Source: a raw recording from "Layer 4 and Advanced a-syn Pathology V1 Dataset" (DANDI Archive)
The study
Alpha-synuclein preformed fibrils, which seed Lewy-like aggregates, were injected into mouse primary visual cortex (V1), and neuronal calcium was imaged there in vivo to follow layer 4 activity (3-6 months after injection) and activity at advanced pathology (11-13 months, other mice).

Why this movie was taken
It is one of many recordings, not chosen for what it shows. Live Scnn1a-Cre:GCaMP8s mouse 1086, 4 months after injection; the file does not say whether fibrils or control. The run is labelled DG, read as drifting gratings; stimulus times are not stored. Two-photon imaging at 10 Hz of GCaMP8s, mainly in layer 4 excitatory neurons, brighter when they fire; aggregates are not labelled. Left: fluorescence, fixed contrast. Right: same field, dF/F against each pixel's 30th percentile in this clip, black 0% to white +95%; speckle is noise, embossed edges are tissue motion. Clip 0-59.6 s, 150 frames 0.4 s apart, each averaging 4 raw frames (246-845 of 1500), so fast events are blurred. Frames rigidly aligned and smoothed; bleaching uncorrected. Spatial scale not recorded; the picture may be rotated or mirrored.

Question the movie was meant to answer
During the visual stimulation run, which labelled cells change in fluorescence, when, and are changes isolated or shared across the field?

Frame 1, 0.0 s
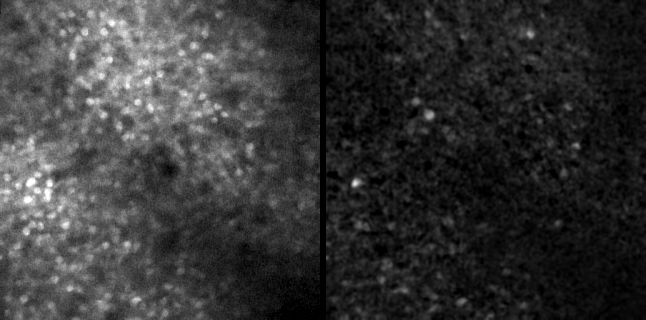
The field holds layer 4 excitatory neurons of mouse V1, the main cortical target of visual input relayed by the thalamus. Spikes open voltage-gated calcium channels, calcium binds GCaMP8s, and the soma brightens, then fades over hundreds of milliseconds as calcium is cleared and the sensor unbinds. In mouse V1, many such cells prefer particular grating orientations or directions, so each grating should recruit its own scattered subset, while running or arousal can shift many cells together. The run probes that recruitment in cortex that may or may not carry seeded alpha-synuclein aggregates; this mouse's group is unknown.

At this moment the network is sparsely active. Dozens of labelled somata crowd two bright patches over diffuse neuropil, yet only a few stand clearly above their own baseline: one strongly, within the brightest cluster, and a moderately raised neuron with a weaker neighbour beside the other patch, plus a few fainter cells elsewhere. Most bright somata are near baseline, so their brightness probably reflects sensor expression, focus or steady resting calcium rather than a current burst. The dark gaps are probably vessels or poorly labelled or out-of-focus tissue; they cannot be read as pathology. Without stimulus times, these active cells could be grating-driven or spontaneous.

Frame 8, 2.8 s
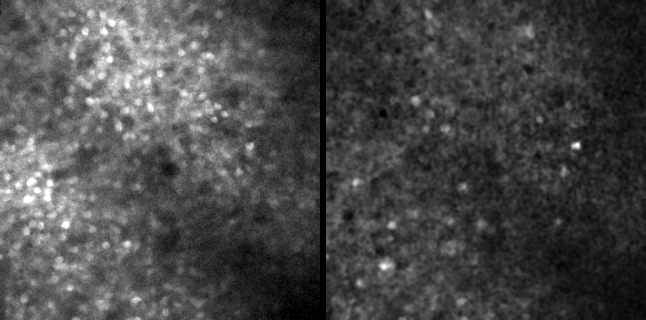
Layer 4 activity passes between small, scattered groups of neurons. By 0.4 s three somata below the brightest cluster have brightened nearly together, while the neuron beside the other patch, already raised, climbs further. Their time courses then diverge: the lowest of the three and the one farthest from the cluster have largely faded by 1.6 s, but the third stays bright until about 2.0 s before falling. Because GCaMP8s decays within hundreds of milliseconds, that cell probably kept firing, whereas its partners fired briefly. The cluster neuron active at the start declines only slowly, which also suggests continued spiking.

By 2.8 s a different neuron, next to the lowest of the three, has switched on, and one at the far side of the field has strengthened since 2.4 s. This turnover fits stimulus-selective recruitment or spontaneous firing equally well. The diffuse signal also rises across the field at 2.8 s; shared neuropil input is possible, but one frame cannot exclude motion or a light change.

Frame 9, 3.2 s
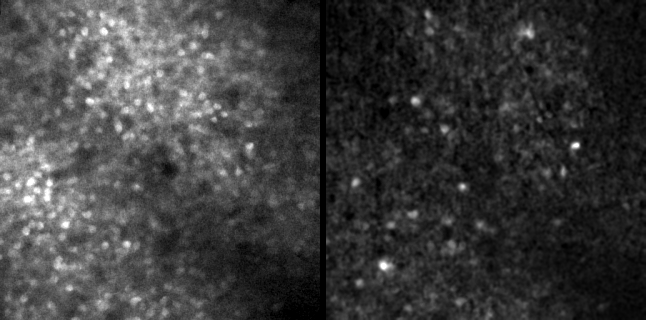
Layer 4 keeps a scattered handful of neurons active or strengthening while the shared signal eases only partly: it halves from 2.8 to 3.2 s but stays well above its level at 2.0 s. Three somata between the two bright patches gain contrast as their surroundings dim, so shared neuropil signal spilling into them cannot explain their rise; calcium is probably still building in these cells as they fire. The neuron at the far side of the field and the strong one below the brightest cluster remain well above baseline, and a fainter cell between two of the three rising somata weakens, so nearby neurons do not change together.

The diffuse rise lasts beyond one frame, the tissue barely shifts between these frames, and somatic detail stays close to its usual sharpness. Brief lateral motion is therefore a poor explanation. Calcium in the neuropil, the mesh of axons and dendrites around the cells, is more plausible, driven by vision or arousal; a small axial shift is not excluded.

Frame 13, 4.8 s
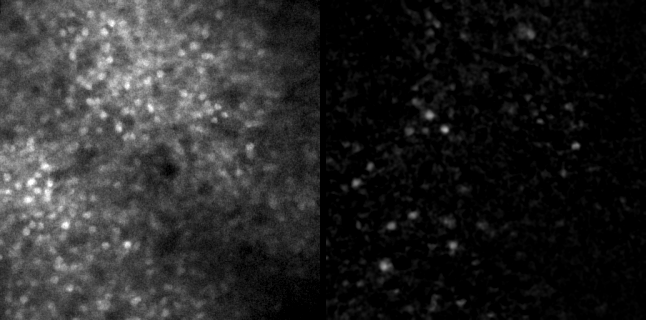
Layer 4 activity keeps moving between neighbouring neurons while the shared signal dies away. Of the three somata that rose between the patches, one dims by 3.6 s and another fades by 4.4 s, but the third strengthens by 4.0 s as two neurons near it switch on. Below the brightest cluster, one neuron peaks around 3.6-4.0 s; two others build by 4.0 s as the strong cell there starts to decline. This staggered timing points to separate spike trains, perhaps from cells with different tuning, although a change of stimulus cannot be confirmed. The far-side neuron stays bright until 4.4 s, then drops within one frame, so its firing probably slowed or stopped.

Diffuse signal rebounds at 3.6 s, then drains in steps and lies below its usual level across the field by 4.8 s. A shared rise of about two seconds fits waning visual or arousal-related neuropil input better than a single jolt. Somata stay sharp, arguing against gross defocus, but a small axial shift or light change could also dim everything, including some of the far-side cell's drop.

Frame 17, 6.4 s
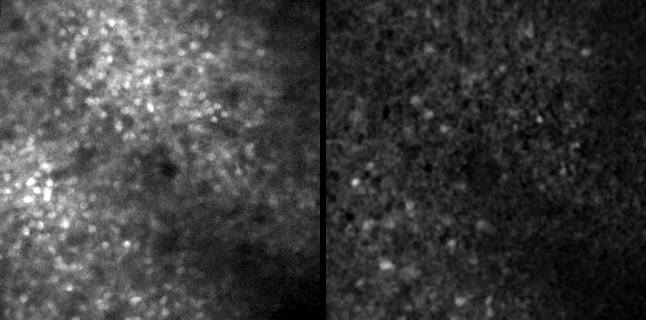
Layer 4 first quiets, then shared signal returns. From 4.8 to 5.6 s, most raised somata between the patches and below the brightest cluster fade together, as expected when firing slows and calcium is cleared. The lowest neuron below the cluster stays visibly raised throughout, so it probably keeps spiking.

At 6.0 s diffuse signal rises abruptly across the labelled tissue, and it strengthens by 6.4 s. This rise outlasts a single frame, so renewed neuropil input, visual or arousal-related, is plausible. However, several spots fall below baseline at 6.0 s and some remain dark at 6.4 s, so tissue displacement or an axial shift may contribute.

Against this background, one neuron in the brightest cluster recovers at 6.0 s and brightens sharply by 6.4 s, while the two between the patches stay weak. That selective rise suggests renewed firing in this cell on top of the shared change. Whether a new grating triggered it remains unknown.

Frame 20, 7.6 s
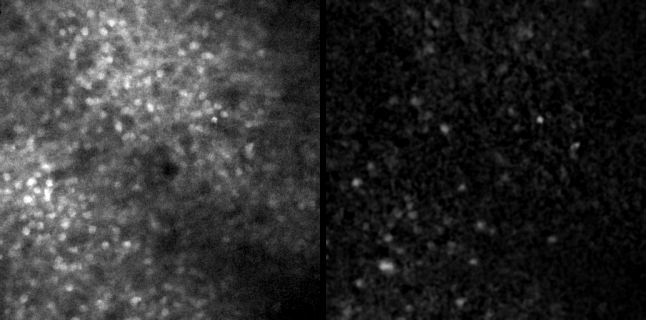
Layer 4 settles into sparse firing as the shared rise ends. Diffuse signal stays elevated through 7.2 s, then drops near baseline by 7.6 s. That duration fits a bout of neuropil input, visual or arousal-related, but the abrupt, field-wide end could also be an axial shift or light change, and some cell-sized spots stay below baseline through 7.2 s.

Individual neurons keep their own timing. A soma between the patches brightens by 6.8 s. A neuron on the other patch's far margin and the far-side neuron that had dropped out at 4.8 s follow by 7.2 s, so the far-side cell takes part in two successive shared rises. All three still stand out after the background falls, so they were probably firing rather than carrying neuropil signal. The lowest neuron below the brightest cluster strengthens to 7.2 s and remains bright, while a smaller neighbour appears then and weakens. The cluster neuron dims after 6.4 s but stays raised. This staggering argues against one synchronous somatic response; a grating trigger remains unknown.

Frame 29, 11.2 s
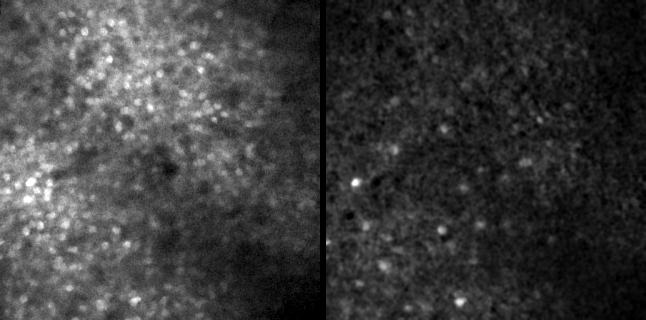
Layer 4 activity narrows to a few sustained neurons while other cells drop out. The neuron on the other patch's far margin and the far-side neuron fade by 8.8 s, so their firing probably slowed soon after 7.6 s. The lowest neuron below the brightest cluster also declines after 8.0 s, then partly recovers by 11.2 s. The active cluster neuron instead becomes much brighter by 10.0 s and remains so, while a neuron farther below the cluster strengthens between 8.8 and 10.0 s. Both stand out at 10.4 s, when diffuse signal is almost absent, so neuropil spillover cannot explain them; they probably keep spiking.

Diffuse signal rises and falls repeatedly. At 9.6 s its rise comes with softened somata and many dark, cell-sized spots, pointing to tissue motion. The rise that starts at 10.8 s and is clear at 11.2 s comes in better focus and with a few recruited somata, so renewed neuropil input is more plausible there. Two somata in and beside the cluster stay below baseline within it, probably because they do not share the input.

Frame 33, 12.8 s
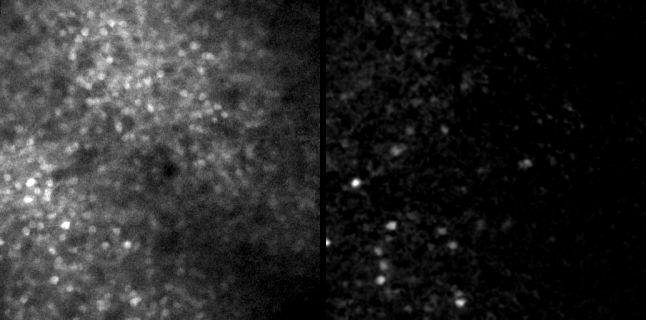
Layer 4 recruits a new, local group while the shared signal drains away. After diffuse signal peaks at 11.6 s, three neurons below the brightest cluster emerge around 12.0-12.4 s, and two of them become prominent. They still stand out at 12.8 s, when the background is near baseline, so they were probably spiking rather than carrying neuropil light. Shared local input or similar tuning could explain their near-coincident rise, but a grating change cannot be confirmed.

Nearby cells diverge. One neuron farther from the cluster fades from 11.2 s as its neighbour brightens to about 12.4 s, then weakens, and a neuron across the field peaks around 11.6 s and declines. The cluster neuron and the lowest one stay bright, suggesting sustained firing. The two somata that stayed below baseline at 11.2 s hold through about 12.0 s, so the shared rise does not recruit every cell it surrounds.

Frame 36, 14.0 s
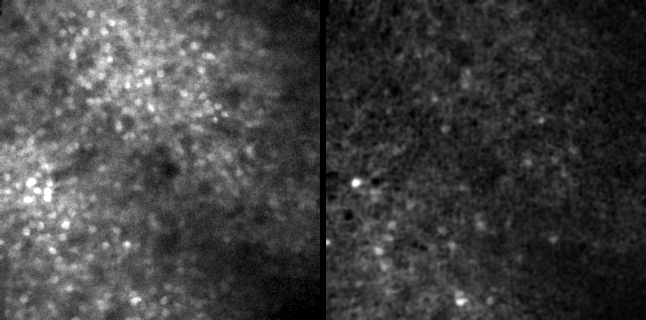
Layer 4 loses most of its recently recruited group, then shared signal returns. Between 12.8 and 13.6 s, the two prominent neurons of that group fade, as do a soma between the patches and one across the field, consistent with reduced firing and calcium clearance. Slight displacement and streaking at 13.2-13.6 s may exaggerate these dips.

At 14.0 s diffuse signal rises within one frame across the field, including poorly labelled tissue. That extent makes a light or axial change plausible alongside neuropil input, although the somata look sharp. The responses still differ between cells: in the column below the cluster, the top neuron strengthens while the bottom one, brightest at 12.8 s, merges into the background. This reversal suggests separate firing histories rather than a lasting local ensemble. The cluster neuron and the lowest one remain bright, so they probably keep spiking. Two spots in and beside the cluster stay dark amid the rise; they may be non-participating somata, but local displacement is also possible.

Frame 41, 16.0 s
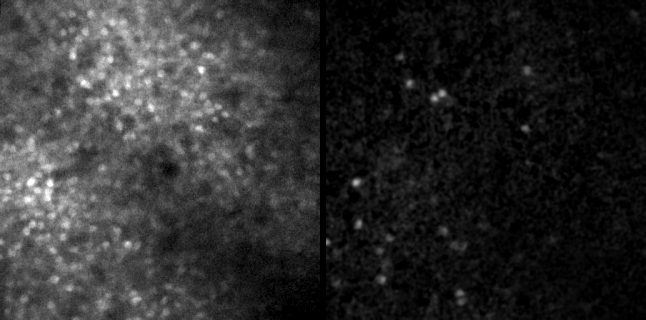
Layer 4 hands activity from the brightest-cluster side to neurons in the other patch, and this turnover outlasts the shared signal. Diffuse signal strengthens to 14.4 s, then drains from about 15.2 s to near baseline at 16.0 s. A rise lasting over a second fits neuropil input from vision or arousal, but does not exclude an axial shift or light change.

In the other patch, one neuron grows from a faint start to a peak at 14.8 s. Its immediate neighbour joins at 15.2 s, and more scattered cells stand out by 15.6 s. Most remain visible after the background falls, so spillover cannot explain them; they probably fired in sequence, perhaps with related tuning.

Meanwhile the long-active cluster neuron and the lowest one both weaken after 14.8 s, probably as firing slows, whereas a neuron just below the cluster switches on at 15.2 s and peaks at 15.6 s. A soma between the patches brightens only at 14.4-14.8 s, suggesting a shorter burst. Whether a grating change drove this handover remains unknown.

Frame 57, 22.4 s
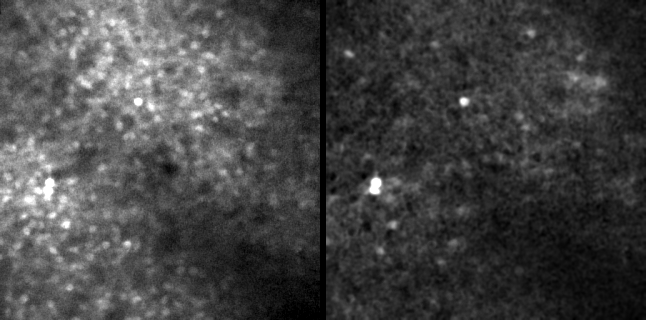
Layer 4 concentrates its strongest activity in a very small set of neurons. By 17.2 s the group recruited in the other patch has mostly faded, as expected when firing slows and calcium is cleared, and by 18.0 s only a soma toward that patch's edge stands out modestly. At 18.4 s a cluster neuron that had been near baseline becomes intensely bright, and its adjoining neighbour rises with it to a peak at 18.8 s. Both sag by 20.8-21.2 s, the neighbour much further, then both surge again at 22.0 s. The first cell stays raised throughout, far longer than one GCaMP8s transient, so it probably fires repeatedly. The pair may share input, although light from one could contaminate the other.

A neuron in the other patch switches on at 22.0 s and is far above the diffuse signal by 22.4 s, so spillover cannot explain it. Both surges of the cluster pair come with field-wide diffuse rises, peaking near 18.4 and 22.4 s. These follow earlier peaks near 2.8, 6.4, 11.6 and 14.4 s, an average spacing of about 4 s. Such a rhythm favours visual drive by repeated gratings over irregular arousal or motion, though stimulus times would be needed to prove it.

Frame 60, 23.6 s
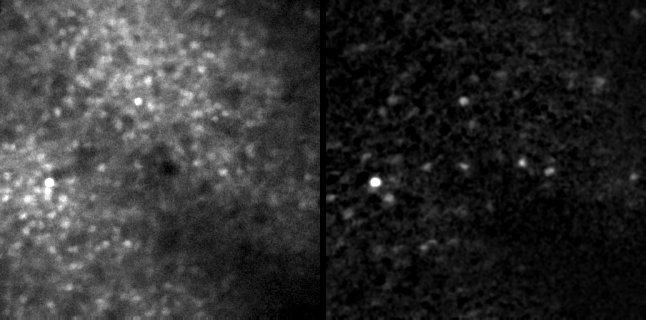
Layer 4 passes activity to a new, scattered set of neurons as the shared signal drains away. Four somata along the near margin of the other patch are faint at 22.8 s, strengthen by 23.2 s and remain distinct at 23.6 s, when the diffuse signal is near baseline. They were therefore probably spiking rather than carrying neuropil light. Their similar onset suggests common input or related tuning, but a grating change cannot be confirmed. A fifth soma among them brightens only briefly around 22.8 s.

The two adjoining cluster neurons now part. One stays intensely bright, probably through continued firing, while the other falls over about a second, most steeply between 22.8 and 23.2 s, and is near its surroundings by 23.6 s. This makes light spillover an unlikely explanation for their earlier shared rise, though a focus shift could exaggerate the steepest step. The bright neuron in the other patch fades more gradually after 22.8 s, as expected when spiking slows and calcium clears.

At 23.2 s many cell-sized spots turn dark while the neuropil is still raised and the somata soften, so axial motion probably contributes to the shared change.

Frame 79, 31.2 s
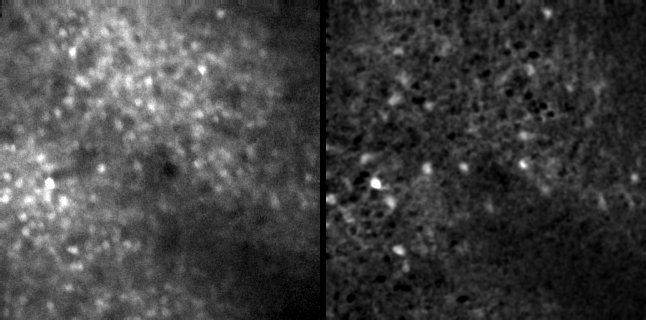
Layer 4 goes quiet, then re-recruits part of an earlier group. By 24.8 s most active somata and the diffuse signal have sunk to near baseline while somata stay sharp, consistent with less firing and neuropil input, although an axial or light change could contribute. The neuron in the other patch fades gradually to 26.0 s. The persistent cluster neuron dims but stays raised, probably through continued, slower spiking.

At 28.4 s a neuron at the field's outer edge switches on; by 30.0 s one in the other patch and one below the cluster join it. Two of the four margin somata seen at 23.6 s are distinct again at 30.0 s, and a third by 31.2 s. Their return suggests recurring common input, possibly a repeated grating, but returning to a similar focal depth could mimic it.

By 31.2 s diffuse signal is strong, but softened somata and many dark, cell-sized spots point to tissue motion. This also makes the cluster neuron's apparent rebound uncertain.

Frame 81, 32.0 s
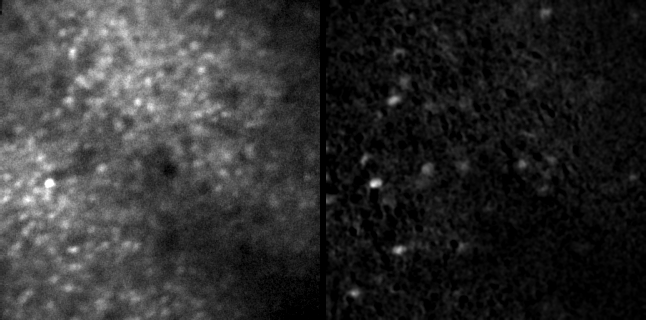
Layer 4 narrows its activity to a few persistent neurons as the shared signal collapses. Diffuse signal falls in two steps, at 31.6 and 32.0 s. Fewer dark, cell-sized spots at 31.6 s suggest that focus partly recovers, so easing motion may explain part of the fall alongside reduced neuropil input. The cluster neuron stays intensely bright at 31.6 s despite this, which makes its rebound more convincing as real, continued firing.

A neuron below the cluster and one in the other patch strengthen at 31.6 s and still stand out at 32.0 s, so spillover cannot explain them; both probably spiked through the decline. Two somata between the patches instead fade mainly between 31.6 and 32.0 s, and the outer-edge neuron weakens, as expected when firing slows.

A neuron farther below the cluster appears only at 32.0 s. However, stretched somata and embossed edges then reveal lateral tissue motion, so its onset and the last dimming remain provisional.

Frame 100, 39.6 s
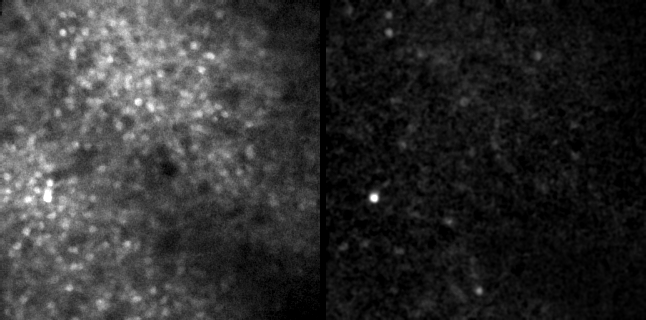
Layer 4 drops to very sparse firing, then shifts its strongest activity to a different cluster neuron. With somata sharp again at 33.2 s, the persistent cluster neuron still stands out. It fades stepwise to near baseline by 36.0 s, as expected when sustained spiking slows and calcium clears. At 38.8 s a third neuron in the same row, just beyond the adjoining neighbour of 22.4 s, becomes the brightest response in the field. That neighbour brightens with it for less than a second, then fades. Three touching layer 4 cells can therefore fire in different combinations, so light spillover alone cannot explain them.

In the other patch, one neuron almost disappears at 34.4 s, then returns at 34.8-35.2 s together with two neurons toward the patch's outer edge. The edge pair fades by 37.6 s and brightens together again at 38.4-38.8 s. Repeated joint timing suggests shared input.

Diffuse signal is low at 33.2-34.4 and 36.0-38.0 s and rises across the sharply focused field at 34.8 and 38.4 s. These rises, about 4 s apart, coincide with the recruitment above, so repeated gratings are a good candidate, though unproven. The provisional neuron farther below the cluster is only faint at 33.2 s, so motion may have exaggerated its onset.

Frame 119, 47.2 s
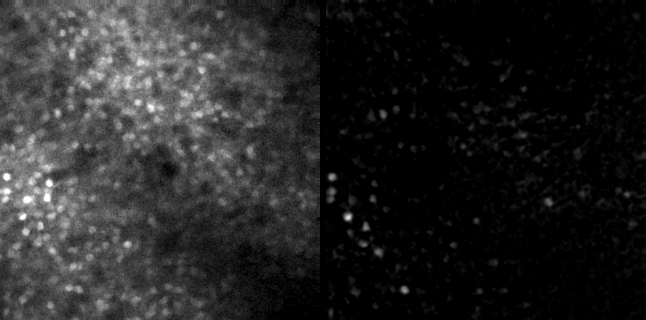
Layer 4 activity spreads from one dominant neuron to a loose group around and below the brightest cluster. The cluster neuron that dominated at 39.6 s stays strong until about 42.4 s, then weakens stepwise and is only faint by 47.2 s, as expected when prolonged firing slows. Meanwhile three separated neurons, one just below the cluster, one at its outer margin and one lower down, rise together at 40.0-40.4 s and stay raised, with fluctuations, for about seven seconds. Their near-coincident start and long course suggest common input or related tuning. A second neuron at the outer margin and another by the cluster join at about 46.0 s; the latter peaks at 46.4 s and is already declining at 47.2 s, although it still stands out once the background falls. A grating trigger remains unproven.

Elsewhere recruitment is brief: the edge pair in the other patch fades by 40.8 s, and a soma between the patches peaks around 44.8 s.

Embossing at 40.8 and 43.2 s makes changes there provisional. Diffuse signal rises at 42.8 and 46.0 s, extending the roughly 4 s rhythm, nearly vanishes at 44.8 s and collapses by 47.2 s; a focus shift may contribute alongside neuropil change.

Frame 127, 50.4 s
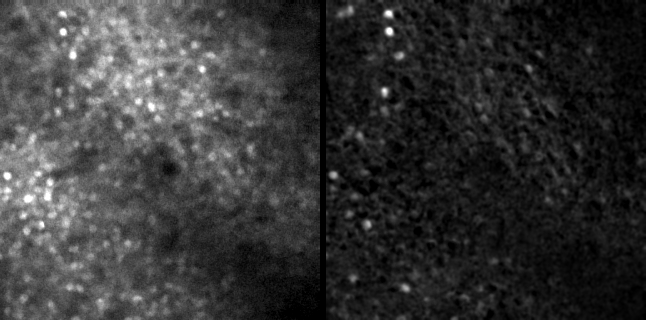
Layer 4 shifts its strongest activity from the group below the brightest cluster to neurons on the flank of the other patch. Most of the lower group fades by 48.4-49.2 s, as expected when firing slows and calcium is cleared, although one neuron at the cluster's outer margin stays raised.

On the flank, two neighbouring neurons switch on at 48.8 s. They are the same edge pair that brightened together at 34.8-35.2 and 38.4-38.8 s, so this is recurrence of a pair, which suggests common input. One is intense at once; its partner stays moderate until 50.0 s. They stand out at 49.2 s, when diffuse signal is nearly absent, so neuropil spillover cannot explain them. Their onset also precedes the next shared rise, so it need not be driven by the same event. A third neuron strengthens by 50.0 s and a fourth by 50.4 s. This staggered local recruitment could reflect shared input or related tuning, but a new grating cannot be confirmed.

Two lower-group cells recover by 50.4 s, so the handover is incomplete. Embossed edges and dark, cell-sized spots then point to tissue motion, making the fourth neuron's onset and the diffuse rise provisional.

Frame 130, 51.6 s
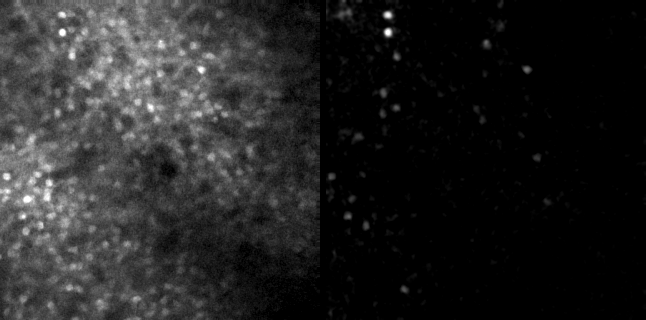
Layer 4 sheds its shared signal while two neighbouring neurons on the other patch's flank keep responding strongly. Both stay intense through 51.6 s, nearly three seconds after onset and far longer than one GCaMP8s transient, so they probably keep spiking. The fourth flank neuron is still distinct at 50.8 and 51.2 s as embossing eases, which makes its provisional onset more credible. It and the third then fade, as expected when firing slows and calcium clears.

A smaller cell beside the fourth emerges by 50.8 s, while a neuron in the other patch strengthens and another there stands out by 51.2 s. Both patch neurons survive the background's collapse, so neuropil spillover alone cannot explain them; the flank recruitment is therefore part of scattered activity, not an isolated local event.

Diffuse signal outlasts the embossing at 50.8 s, then falls near baseline by 51.6 s. Waning neuropil input is plausible, but many somata dim with it, so a light or axial change may contribute.

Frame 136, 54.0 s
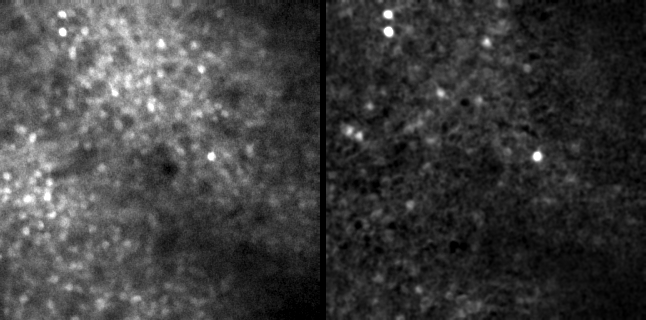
Layer 4 recruits a new neuron on the far flank of the other patch while the two adjoining flank neurons keep responding. This neuron is barely raised until 52.8 s, then climbs from 53.2 s to become intense by 54.0 s. GCaMP8s rises much faster than this ramp, so calcium is probably building over a train of spikes. Its rise begins while diffuse signal is low, so spillover cannot start it. Two neighbours between the patches also strengthen gradually from 52.4 s.

The flank pair has now stayed bright for over five seconds, suggesting prolonged firing, although the saturated display hides rate changes. Meanwhile, a neuron below the brightest cluster brightens around 52.4-52.8 s and then fades, as does one farther below it, so recruitment and loss overlap.

Diffuse signal flickers at 52.4 s, then rises at 53.6-54.0 s. Softer somata, dark spots and embossed edges at 54.0 s suggest motion, making late brightening within the other patch provisional.

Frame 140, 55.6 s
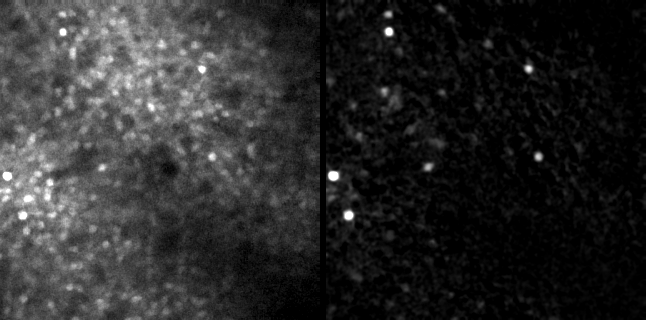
Layer 4 shifts its strongest activity back to the brightest cluster as several older responses decay. At 54.4 s a neuron in the other patch jumps from faint to intense, and one between the cluster and the nearby dark gap appears. By 54.8 s two separated cluster neurons switch on, and they stay intense through 55.6 s, when diffuse signal is near baseline. Spillover cannot explain this, so both probably kept firing. These two belonged to the loose group active together at 46-47 s, so they are recruited jointly again. The near-coincident onsets fall within a shared rise about 4 s after the previous one, which makes a new grating plausible but unproven.

The far-flank neuron stays intense to 55.2 s and then declines, the pair between the patches fades mainly between 54.4 and 54.8 s, and one flank neuron dims while its neighbour stays bright, so that pair separates as firing slows unequally.

Two neurons in the other patch remain distinct at 54.4 s as motion signs ease, making their provisional brightening more credible; both then fade. Dark spots and stretched somata at 54.8 s make motion a contributor to the shared signal, alongside probable neuropil input.

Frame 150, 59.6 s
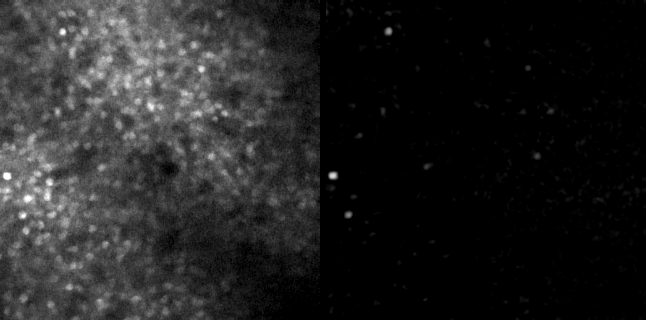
Layer 4 ends the clip by running down to a few slowly fading neurons, with little new recruitment. The two cluster neurons separate: one declines from about 58.0 s, while the other stays intense to 58.8 s and visibly dims only at 59.2-59.6 s. Both outlast single GCaMP8s transients, so they probably kept spiking and slowed at different times. The brighter flank neuron remains raised more than ten seconds after its onset, although its partner has nearly gone. The far-flank neuron and the one beside the dark gap fade to faint traces.

The third flank neuron recruited at 50.0 s strengthens again to 56.4 s and is weak by 57.6 s, consistent with a second, brief burst.

Diffuse signal rises across the field at 58.4 s and collapses by 58.8 s while both cluster neurons keep their own courses, so shared signal and somatic firing remain separable. This last rise comes about 4 s after the one at 54.4-54.8 s, in step with the rhythm of the clip and so with probable repeated gratings. Reduced input could explain the final quiet, but uncorrected bleaching or an axial shift may deepen it. Neither the tuning of any cell nor any effect of alpha-synuclein can be inferred here.

